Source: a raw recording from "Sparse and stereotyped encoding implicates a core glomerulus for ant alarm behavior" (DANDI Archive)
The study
The authors image living clonal raider ants (Ooceraea biroi) by two-photon microscopy to ask how alarm pheromones and other odours are represented across the glomeruli of the antennal lobe, the brain's first smell centre, and how alike this is between individuals.

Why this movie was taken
It is one of many recordings, each with one odour: an alarm pheromone, a general odorant or paraffin oil as control. Here a 55-day-old transgenic worker received the general odorant ethylpyrazine (48%) from 2.3 to 7.3 s. GCaMP6s in olfactory sensory neuron axons brightens as calcium rises. Right antennal lobe; up is lateral, right is anterior, though the picture may be rotated or mirrored. Left panel: fluorescence, dim planes brightened. Right panel: rise over the first two volumes, black (0% or less) to white (+597%); falls are not shown, and movement or depth drift can cause speckle, patches or bright edges. Both are maximum projections of 8 of 33 planes, 15 µm apart, at 35-140 µm depth, so depth is lost. 40 volumes, about 1.2 s apart, 0 to 47.18 s; 0.385 µm per pixel. Sideways shifts were corrected; bleaching was not.

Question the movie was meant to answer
Does calcium in the sensory axons change around the ethylpyrazine stimulus, and if so where, when and for how long?

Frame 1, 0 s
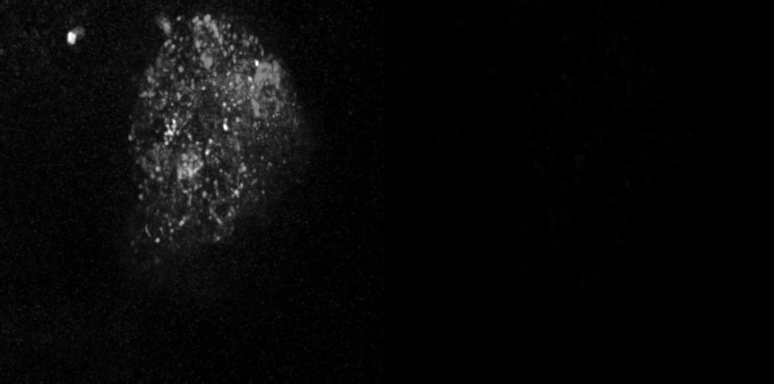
The olfactory sensory neurons are at rest, because ethylpyrazine will not reach the antenna until 2.3 s. Their cell bodies lie in the antenna, and only their axon endings are seen here, packed into the antennal lobe. In insects generally, neurons carrying the same odorant receptor converge on the same glomerulus, a ball of synapses where they pass their signal to local interneurons and projection neurons. Clonal raider ants have about 500 glomeruli, so an odour can be represented by which ones become active. When an odorant opens the receptor channels, the neurons fire and calcium enters their terminals, brightening GCaMP6s. Recording the axons therefore reads the input to the lobe, before its output neurons.

The resting terminals already outline the lobe, with fine puncta and a few larger, denser patches, including one at the edge that is probably anterior and another nearer the middle. These patches are probably glomeruli or groups of them, but differences in resting brightness may reflect axon density, sensor level or depth as much as calcium. The rise map is almost black, as it must be since this volume helps define the baseline, so it cannot rule out steady ongoing activity. The test is whether ethylpyrazine recruits particular glomeruli, and for how long.

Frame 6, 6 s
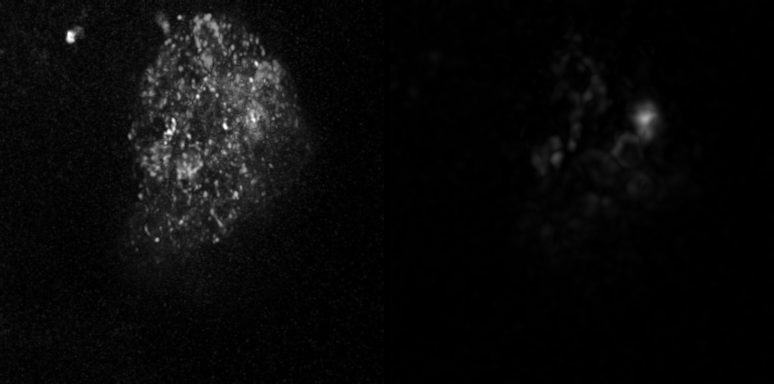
Ethylpyrazine now appears to be driving a restricted set of sensory neurons, whose terminals are filling with calcium while the odour is still on. The strongest input arrives at one compact focus near the anterior edge, just medial to the dense resting patch. It is clear at about 5 s and roughly doubles by 6 s, when its brightest part is about 400% above rest. A weaker cluster rises posterior to the middle patch, which itself barely changes, so resting brightness does not predict response.

The focus is only about 7-10 µm across, which suggests one glomerulus or part of one; overlapping depths prevent a firm count. The terminals were still at rest at 3.6 s, so the lag after valve onset is 1.3-2.5 s, probably set by odour delivery and slow GCaMP6s kinetics. A lateral chain, faint at 5 s, reaches about 40% above rest by 6 s, and curved rims appear in the middle of the lobe. With only paraffin oil, this ant's lobe shows rises of about 15% or less in those areas, so some of this is probably weaker odour input, although movement could sharpen the rims. Most of the lobe is still near baseline (median rise about 9%), so any broader calcium rise has barely begun.

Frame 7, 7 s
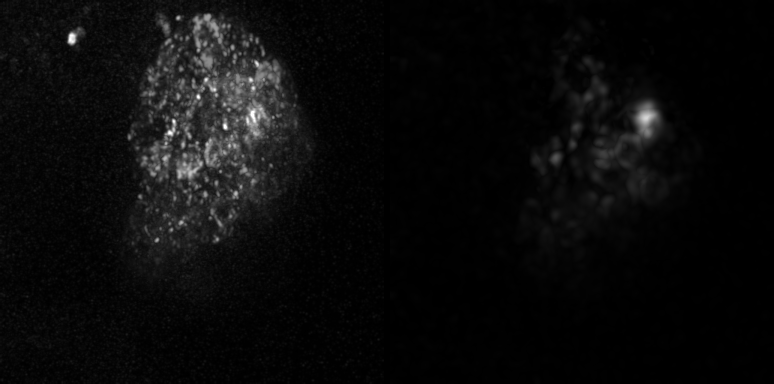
Calcium is still building in the terminals at the anterior focus just before the odour valve closes at 7.3 s, so the sensory neurons feeding it have probably kept firing, though slow GCaMP6s would also prolong the climb. The focus intensifies in place, to about 500% above rest at its brightest, and a smaller knot on its medial side strengthens with it. That could be a second glomerulus or another part of the same one. The weaker posterior cluster has nearly levelled off, perhaps because its neurons bind ethylpyrazine less well or adapt sooner.

The response is also broadening. Terminals in the middle of the lobe, between these two sites, double their rise within one volume to about 80%, and they brighten in the raw fluorescence too. About half the lobe is now more than 20% above rest. With paraffin oil alone, less than a tenth of this ant's lobe reaches that level at the same time, and the middle of the lobe rises only about 10%. Weaker, slightly later sensory input is therefore the best explanation, probably from neurons less sensitive to ethylpyrazine. Tissue movement may shape the parallel bands and rims, but it is unlikely to create the whole rise.

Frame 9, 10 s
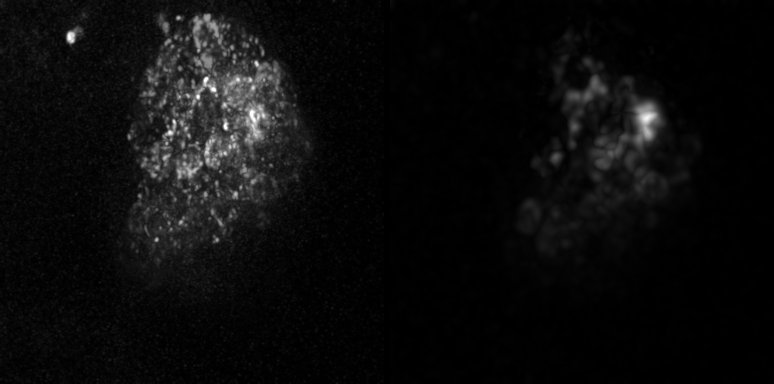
The sensory terminals have not begun to recover, although the odour valve closed at 7.3 s. At the anterior focus, calcium climbs further to 10 s and the medial knot brightens until the two almost merge. Lingering ethylpyrazine, continued firing after offset, or slow calcium clearance and GCaMP6s decay could each sustain this signal, but decay alone would not explain further growth. A late maximum is usual here: earlier work on this species measured peak odour responses over volumes 9-14, starting with this one (PMC11265976). The posterior cluster holds near its earlier level.

Elsewhere the weaker rises grow together. The brightest knot of the lateral chain more than doubles from 7 s to about 140%, the middle of the lobe reaches about 110%, and rounded outlines appear at the anterior-medial and posterior-medial edges. Some 60% of the lobe is now more than 20% above rest, and its raw fluorescence is up by about a fifth, whereas paraffin oil in this ant changes it by only 1-2%. This points to real, graded sensory input across much of the lobe, strongest at the focus. The rounded shapes suggest axon terminals around the rims of glomeruli. Fine puncta also rearrange, so depth drift may alter individual outlines.

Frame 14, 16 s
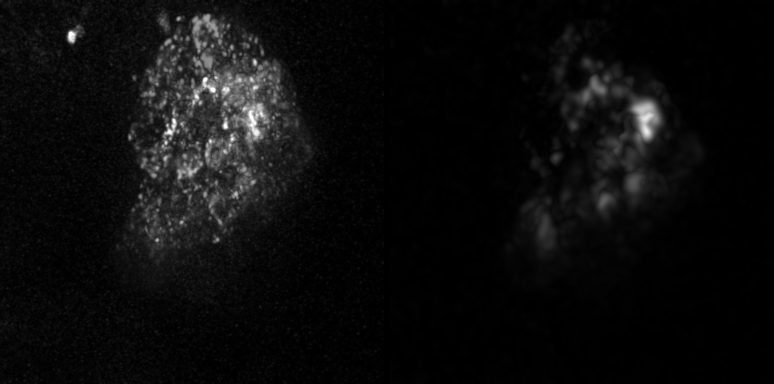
The sensory terminals at the anterior focus still hold high calcium at 16 s, almost 9 s after the valve closed, and the medial knot has merged with them into one broader patch about 14 µm long. In other neurons GCaMP6s usually decays within a few seconds, so slow sensor decay alone is unlikely to explain this. Ethylpyrazine lingering on the antenna, or firing that outlasts the odour, could maintain it. Drift is a poor explanation for its presence, because paraffin oil gives no comparable signal at this place in the same ant.

The weaker responses now separate in time. The posterior cluster has lost roughly 40% of its rise, as expected if its neurons are recovering, and the middle of the lobe has dropped by about a quarter since 10 s. The lateral chain instead creeps up to about 160%. Over the lobe as a whole the rise stays on a plateau, with about 60% of the area more than 20% above rest. At the medial edge, signals switch between rings and filled patches from one volume to the next, too erratically for a smooth calcium change, so glomeruli there are probably moving through the imaged planes on top of a real rise.

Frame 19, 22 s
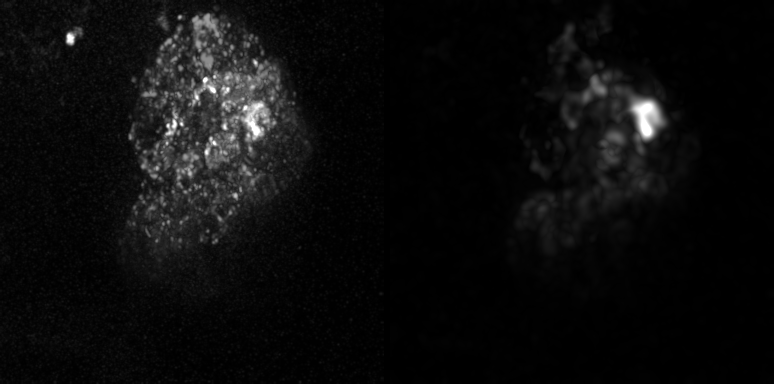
Calcium at the anterior focus appears to be still climbing in the sensory terminals rather than recovering, although ethylpyrazine was switched off almost 15 s ago. The rise strengthens mainly from 19 s, from an average of about 260% to nearly 340% above rest, and the seams inside the patch fill in until it is nearly solid; the same terminals brighten in the raw fluorescence. Slow GCaMP6s decay cannot produce new growth. Renewed or continued firing, perhaps driven by odour lingering on the antenna, could do so. Some of the last step may be movement, because the puncta across the lobe fit their usual pattern less well at 17 s and again at 22 s, as they would if the tissue shifted in depth. The focus is thus secure as a response, but its exact height here is not.

The rest of the lobe stays on its plateau. The lateral chain changes little, at about 150-165%, and a rounded, glomerulus-like outline persists in the middle of the lobe at about 100%. The medial signals weaken overall after further ring-to-patch switching, so movement still distorts them most. Meanwhile the dense middle patch has lost about a fifth of its resting fluorescence, through a shift in depth or a fall in tonic calcium.

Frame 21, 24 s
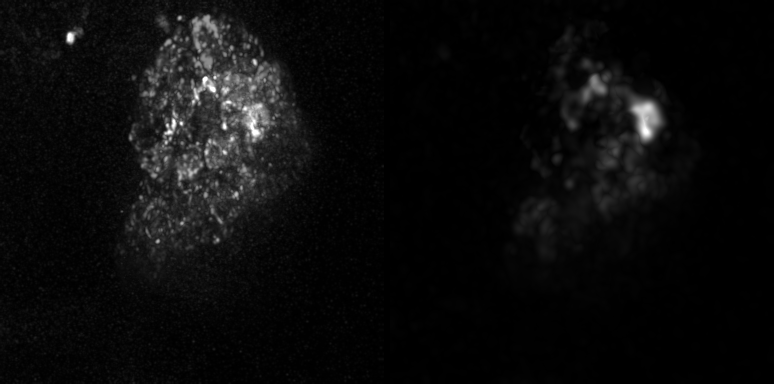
The sensory terminals at the anterior focus lose about a fifth of their signal for the first time since the climb from 19 s, but this cannot yet be called recovery. The focus is almost unchanged at 23 s, then dims within one volume, from about 325% to 265% above rest, leaving its medial end brightest and the seams inside it visible again. Falling calcium could do this if firing has slackened. However, puncta in the quiet parts of the lobe, displaced at 22-23 s, move back toward their usual pattern at the same step. That favours the tissue settling back in depth, so that part of the earlier gain is lost together with the displacement. The ring-shaped resting patch at the lateral tip keeps its form, so the shift is probably small.

Other sites behave differently. Medial patches brighten at 23 s and fade by 24 s, too abruptly for smooth calcium clearance, and the mid-lobe outline breaks into speckle while dimming only slightly. The brightest knot of the lateral chain rises to nearly 200%, its highest value so far. A general drop in sensory firing would not spare it, so the dip at the focus is local or mechanical rather than lobe-wide recovery.

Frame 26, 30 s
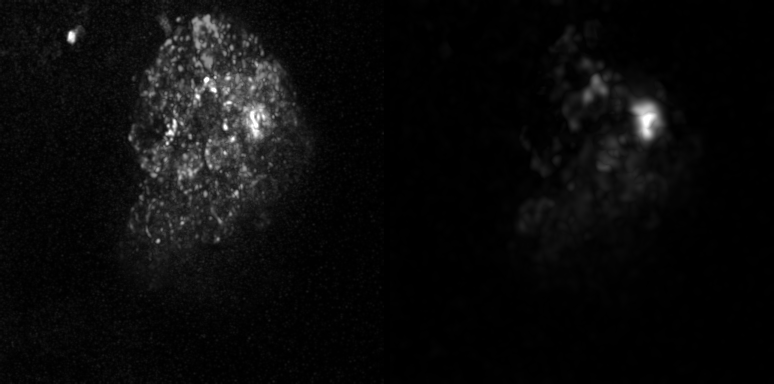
The sensory terminals at the anterior focus still show high calcium about 23 s after ethylpyrazine ended, with a fluctuation on top that is probably movement rather than firing. The focus stays low at 25 s, fills in and brightens to about 320% above rest at 27-28 s, then returns by 29-30 s to nearly the same level and seamed shapes it had at 24-25 s. Such repeating shapes fit one group of terminals being cut at alternating depths, perhaps as muscle or haemolymph pumping rocks the brain. The dip at 24 s was therefore not the start of recovery.

The anterior-medial edge supports this: a ring appears at 27 s, as the focus brightens, becomes a patch by 28-29 s and is almost gone at 30 s. Renewed firing could brighten both sites, but would not readily turn a ring into a patch.

Beneath the jitter, the weaker responses are beginning to fade. The inner lateral chain, the middle of the lobe and the medial edges all lose strength by 30 s, and the chain's bright knot slips from about 165% to 140%. A gradual decline shared by separate sites fits slow clearance of calcium or of the odour, and makes a fixed depth offset a poor explanation for them.

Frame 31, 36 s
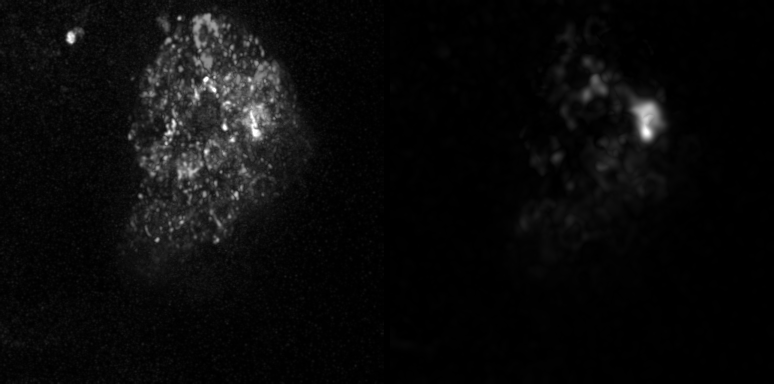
The sensory terminals are now recovering slowly over much of the lobe, about 29 s after ethylpyrazine ended, while the anterior focus lags behind. The middle of the lobe falls from about 80% to 60% above rest between 30 and 36 s, the inner lateral chain and the medial edges fade too, and the lateral knot slips from about 140% to 125%. These rises shrink together, though unevenly, as expected if calcium is being cleared and lingering odour is washing away. Bleaching is unlikely to explain it, because the dense middle patch regains brightness over the same seconds.

At the focus the change is smaller. It brightens briefly to about 300% at 31 s, drops within two volumes to about 250%, partly rebounds and stands near 245% at 36 s, with its lateral part lower and its medial end still bright; in the raw fluorescence the cluster narrows to a short bright streak. The step down and rebound look more like a small depth shift than smooth clearance, but the level is below that at 22 s, so a partial fall in calcium is likely. A small posterior patch flickers between volumes, so movement continues.

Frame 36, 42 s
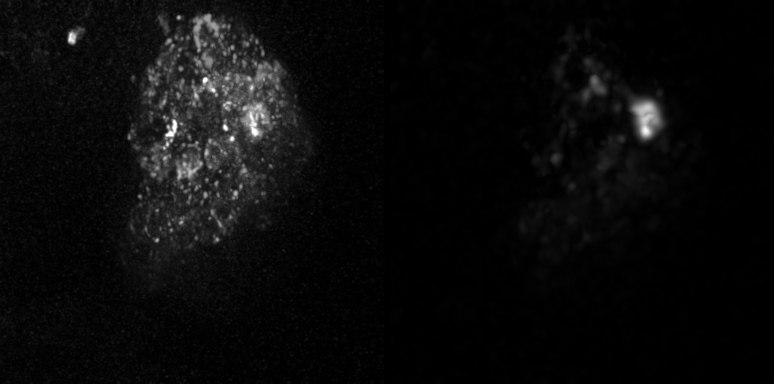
The terminals at the anterior focus still show high calcium about 35 s after ethylpyrazine ended, near 220-260% above rest, while the weaker input elsewhere keeps draining away. The lateral part of the focus brightens modestly at 38-40 s, then settles by 41-42 s into a seamed patch much like that at 36 s. A small depth shift explains such a bump and return better than a new burst of firing.

The same movement probably explains the anterior-medial edge, where a rounded patch brightens at 38-39 s and fades by 42 s, and a posterior outline that appears mainly at 41 s; the raw puncta also rearrange.

The middle of the lobe falls further, to about 40% by 42 s, and the average rise over the whole lobe is now about 30%, against about 45% at 10 s. The lateral knot, near 120%, dims only slightly. The sensory neurons therefore seem to recover at different rates, with the focus slowest. Paraffin oil in this ant gives no more than about 20% at the focus site even this late, so drift can alter the size and outline of the focus but hardly account for its presence.

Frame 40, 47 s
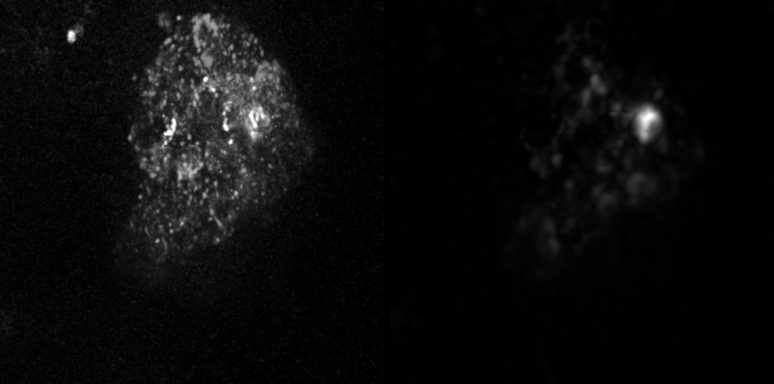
The terminals at the anterior focus have not returned to baseline when the recording ends, almost 40 s after ethylpyrazine stopped. Their signal averages about 200% above rest, some 40% below its highest level, and it changes shape: the seamed patch persists to 45 s, then becomes rounder and brightest in its middle by 46-47 s, losing its posterior-lateral corner. A gradual fall in calcium should dim the patch rather than redraw it, so movement in depth probably adds to a slow decline. Faint rounded patches at the medial edges also strengthen, weaken at 46 s and return at 47 s. The lateral knot falls below its 42 s level, to about 100%, so the terminals there are recovering too.

Overall, ethylpyrazine recruited the focus, a weaker posterior cluster and a lateral chain from about 5 s, then much of the middle and medial lobe within a few seconds. Most of these weaker responses had lost about half their rise by the end, whereas the focus lasted. Another ethylpyrazine trial in this ant also leaves a glowing patch there after the rest has faded, and paraffin oil does not. The lasting response is therefore repeatable, though its exact size and the cause of its long tail remain open.

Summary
Odorant receptors on the antenna turn ethylpyrazine into firing in olfactory sensory neurons, and calcium entering their axon terminals reports input to each glomerulus of the antennal lobe. Until about 4 s the terminals were near baseline. From about 5 s, with odour on from 2.3 to 7.3 s, calcium rose at a compact anterior focus, probably one or a few glomeruli, and more weakly in a posterior cluster and a lateral chain. By 7-10 s the middle and medial lobe had joined: about 60% of the lobe was more than 20% above rest, but only a tenth had doubled. The response was thus broad but steeply graded. The weaker rises held a plateau to about 23 s, then slowly lost about half their strength by 47 s; the posterior cluster fell sooner, by 16 s. The focus climbed to about 22 s, averaging some 340% above rest, and still stood near 200% at the end. Rings that switched to patches, and rearranging puncta, show tissue movement in depth on top of these signals, worst at the medial edges.

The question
Yes for whether, where and when. Calcium rises in sensory terminals from about 5 s (compare 0, 5, 7 and 10 s), most at the anterior focus and less across much of the lobe. The paraffin-oil trial of the same ant shows no focus and no lobe-wide rise around the stimulus, only slowly growing drift. A second ethylpyrazine trial in this ant repeats the focus and the weaker mid-lobe and lateral rises, but hardly the posterior cluster. Duration is partly answered: weaker sites fade over tens of seconds, and the focus outlasts the 47 s recording in both trials. The true decay time was not reached, depth movement blurs short fluctuations and the peak at 22-23 s, and the brightest terminals saturate the display there. One odour does not show that the response is specific to ethylpyrazine.

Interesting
1. The anterior focus outlasts everything else. In the second trial it ends near 80% of its peak while the middle of the lobe falls to about a seventh, and in two other ants a compact anterior patch also stays bright to the end. In fruit flies, sensory axons can likewise show calcium that outlasts the odour (PMC5960692). These neurons may bind ethylpyrazine so well that traces keep them firing, or may clear calcium slowly. Confidence is high that it lasts, low for the cause. A concentration series, with odour measured by photoionisation detector and antennal recordings, would separate lingering odour from lasting firing.

2. Some terminals get dimmer. The dense middle patch loses about a fifth of its raw fluorescence by 22 s and largely regains it by 47 s, while the dense anterior patch loses about 15%; the rise map hides this. The middle patch also dims in the second ethylpyrazine trial, but shows no lasting fall with paraffin oil. Ethylpyrazine may inhibit tonically active receptors, or interneurons may suppress these terminals; a depth shift could mimic both. Confidence is low to moderate. A calcium-independent red marker in the same axons would test it.

3. Some glomerulus-like structures appear as rings. The resting patch at the lateral tip is ring-like from first volume to last, and the focus is a ring in the second trial. Sensory terminals may occupy the rim and leave a core for other neurons; in honeybees, axons from one class of sensilla are mainly restricted to the outer regions of glomeruli (PMC4148592). Confidence is low to moderate, because projection can also create rings. High-resolution stacks of fixed brains with synaptic and projection-neuron labels would show the layout.

